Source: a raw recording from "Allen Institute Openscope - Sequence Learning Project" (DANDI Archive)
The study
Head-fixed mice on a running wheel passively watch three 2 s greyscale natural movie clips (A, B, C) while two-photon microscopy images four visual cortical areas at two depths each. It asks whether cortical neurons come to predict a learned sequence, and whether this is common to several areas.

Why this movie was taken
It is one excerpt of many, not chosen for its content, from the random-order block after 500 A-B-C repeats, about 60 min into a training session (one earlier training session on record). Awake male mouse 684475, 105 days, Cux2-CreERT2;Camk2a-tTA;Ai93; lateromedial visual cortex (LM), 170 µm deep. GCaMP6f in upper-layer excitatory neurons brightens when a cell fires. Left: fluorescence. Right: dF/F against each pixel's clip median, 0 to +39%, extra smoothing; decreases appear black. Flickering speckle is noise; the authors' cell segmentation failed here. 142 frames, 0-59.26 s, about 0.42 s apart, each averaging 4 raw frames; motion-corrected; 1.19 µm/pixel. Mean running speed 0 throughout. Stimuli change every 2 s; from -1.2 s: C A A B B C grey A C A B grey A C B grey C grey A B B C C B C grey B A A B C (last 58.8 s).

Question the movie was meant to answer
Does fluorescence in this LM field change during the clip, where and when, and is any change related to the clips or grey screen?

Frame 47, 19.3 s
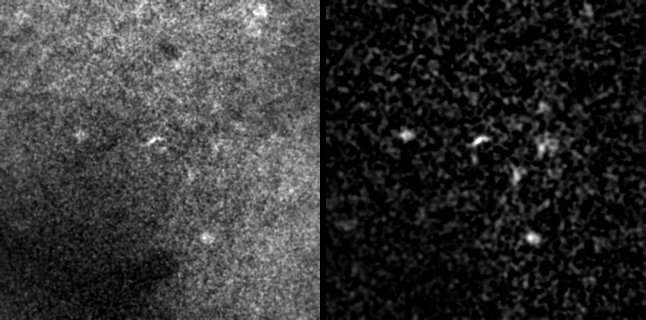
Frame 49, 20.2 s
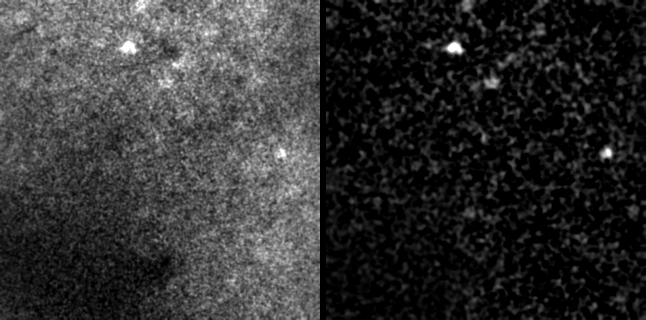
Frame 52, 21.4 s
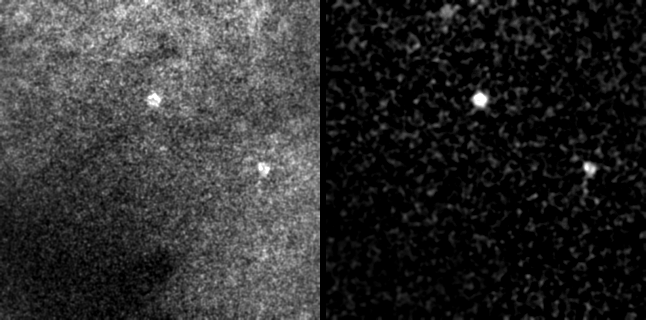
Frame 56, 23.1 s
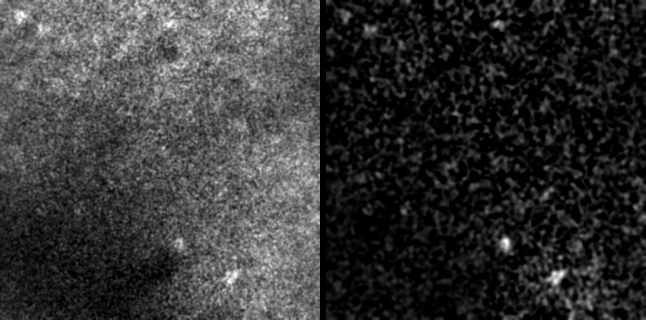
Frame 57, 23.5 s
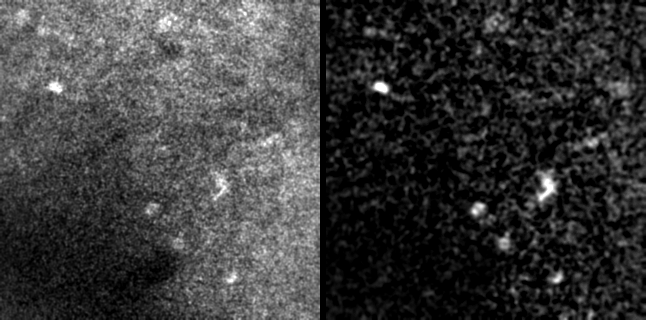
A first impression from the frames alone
Three cells fire in turn in the only grey that replaces C after A-B. Frames: between 21.0 and 22.3 s, 0.2-1.5 s into grey, three somata that were quiet or faint in late B rise one after another, two saturating by 21.4 s and one at 21.9 s. Schedule: this is the only A-B-grey triplet, so the only time the learned A-B prefix is followed by an empty screen. The other B-to-grey change (28.8 s, after C-B) gives no strongly firing soma, and the A-B-B and A-B-C cases show no matching set. Two of the three are not reported firing strongly in any other grey. Inference: this is the pattern expected of an omission response. A single instance, and the raised activity that follows in A, leave spontaneous or arousal-linked firing equally possible.

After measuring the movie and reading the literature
Three cells fire in grey; omission signal unproven
Three nerve cells in a mouse visual area lit up when a blank screen replaced the expected third film clip, but one of them also lit up in two blanks that followed that third clip, and three days later only that cell, weakly, fired again after the same two clips, so three cells signalling a missed expectation is not supported.

When the screen went grey after clips A and B, three of three cell bodies named in this lateromedial field brightened within about 1.5 s, in the one such trial of the clip. They are soma-sized in raw fluorescence, 10 to 15 noise units high, quiet in late B, with no image shift above 0.1 px. P starts first; Q and R start together one frame later. Nothing is projected, so the display did not create them, but 4-frame averaging limits the order and the short excerpt is why the trial is unique.

The needed test, averaging every A-B-grey trial in the block and in the block before training, could not be run. One partial test could: rec_16014986 shows the same field three days later (local registration r 0.80-0.90) and holds one more A-B-grey.

The strongest result against my reading comes from there. Q's only event in that movie's 11 greys is in A-B-grey. It is weak (4.6) but was not matched at any of 400 random sites. Q thus fires in 2 of 2 A-B-greys and 2 of 14 other greys. This is post hoc and one cell of three.

Still, Q's two strongest events are in greys after C, when nothing was missing, so it is not exclusive to omission. P is silent in the second A-B-grey, fires strongly in grey after B-B, and has a smaller event in C. R sits on the crop edge there and is untested. The set recurs in 0 of 1. P's absence counts only moderately, because six B cells dropped from 43/54 to 15/48 B trials, although three A or C cells stayed reliable (22/25 and 17/17).

One-off activity is common: 19 of 36 sites in the main clip are active in a single stimulus. In the second movie, sets in grey follow other prefixes (10 and 6 sites) more than A-B (1 site). Against this, two of the five strongest one-off cells share this grey, an excess that fades at lower thresholds, and the grey itself shows no rise in mean fluorescence, so I do not claim an arousal cause.

Best account, inferred and about 70% likely: one unreliable grey-preferring cell and two sparse events of unknown cause. P may weakly follow B-to-grey steps (2 of 7 against 0 of 9, p 0.17).

No source paper was found. The nearest paper opened is PMC10849505: omitting C raises activity in V1 B cells, with 1 of 107 exclusive to omission. PMC11787536 reports excitatory omission responses at middle depth in LM. Nothing new is established; Q is a lead for two cells' worth of trials at most.

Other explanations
1. Omission response to missing C after A-B (about 10%, mostly for Q or R alone; under 3% for all three as a set). For: Q 2/2 A-B-grey against 2/14 other greys. Against: Q's two strongest events follow C; P 1/2 A-B-greys and also B-B-grey; set recurs 0 of 1.
2. P as an unreliable B-to-grey (offset) cell (about 15%). For: its two largest events both start 0.2-0.3 s after B-to-grey. Against: 2/7 B-to-grey against 0/9 other greys, Fisher p 0.17, and a smaller event in C.
3. Anticipatory C activity (under 3%): none of P, Q, R fires above z 5 in C in the main clip.
4. Motion, focus or display artefact (under 2%): shifts at most 0.1 px, 0 negative counterparts, soma-sized signal in raw fluorescence.

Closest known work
Nearest: PMC10849505 (opened). Passive ABCD gratings, V1 L2/3; raised activity of B-selective cells when C is omitted by holding B; 1 of 107 B-responsive cells fired exclusively in the omission; grey-responsive cells are also counted. Same: passive sequence, L2/3 calcium, omitted C. Differs: B held rather than blank, V1, many trials; P, Q and R are not B cells.
PMC11787536 (opened): images omitted to grey in V1 and LM during a task; excitatory cells overall do not respond except at middle depth in LM. Same: grey omission, LM excitatory. Differs: 750 ms image cycle, task, population mean.
PMC8376248 (opened): stable and single-session L2/3 ensembles, and cells tuned to interstimulus periods. Differs: gratings, blue screen.
PMC8397750 (opened): natural-movie responses in V1 are sparse episodes, stable in time, unstable in gain across weeks; fits the reliability loss seen here.
PMC8397766: search result only.
Left as new: nothing established; one unconfirmed lead on Q.

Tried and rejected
Phase correlation of whole mean images gave only a rough shift, so local patch registration was used. The AM movie of the same mouse is a different field. Counting one-off cells against random placement depends on threshold, so it proves neither reading. An earlier argument that the grey lay in a spell of raised activity was dropped as a cause: neighbouring clips were active (8 and 12 sites) but the grey itself had 3 sites and no rise in mean fluorescence. P's event in C in rec_16014986 passes z 5 in the trace (5.7) but is 4.3 at the exact pixel of the filtered map.

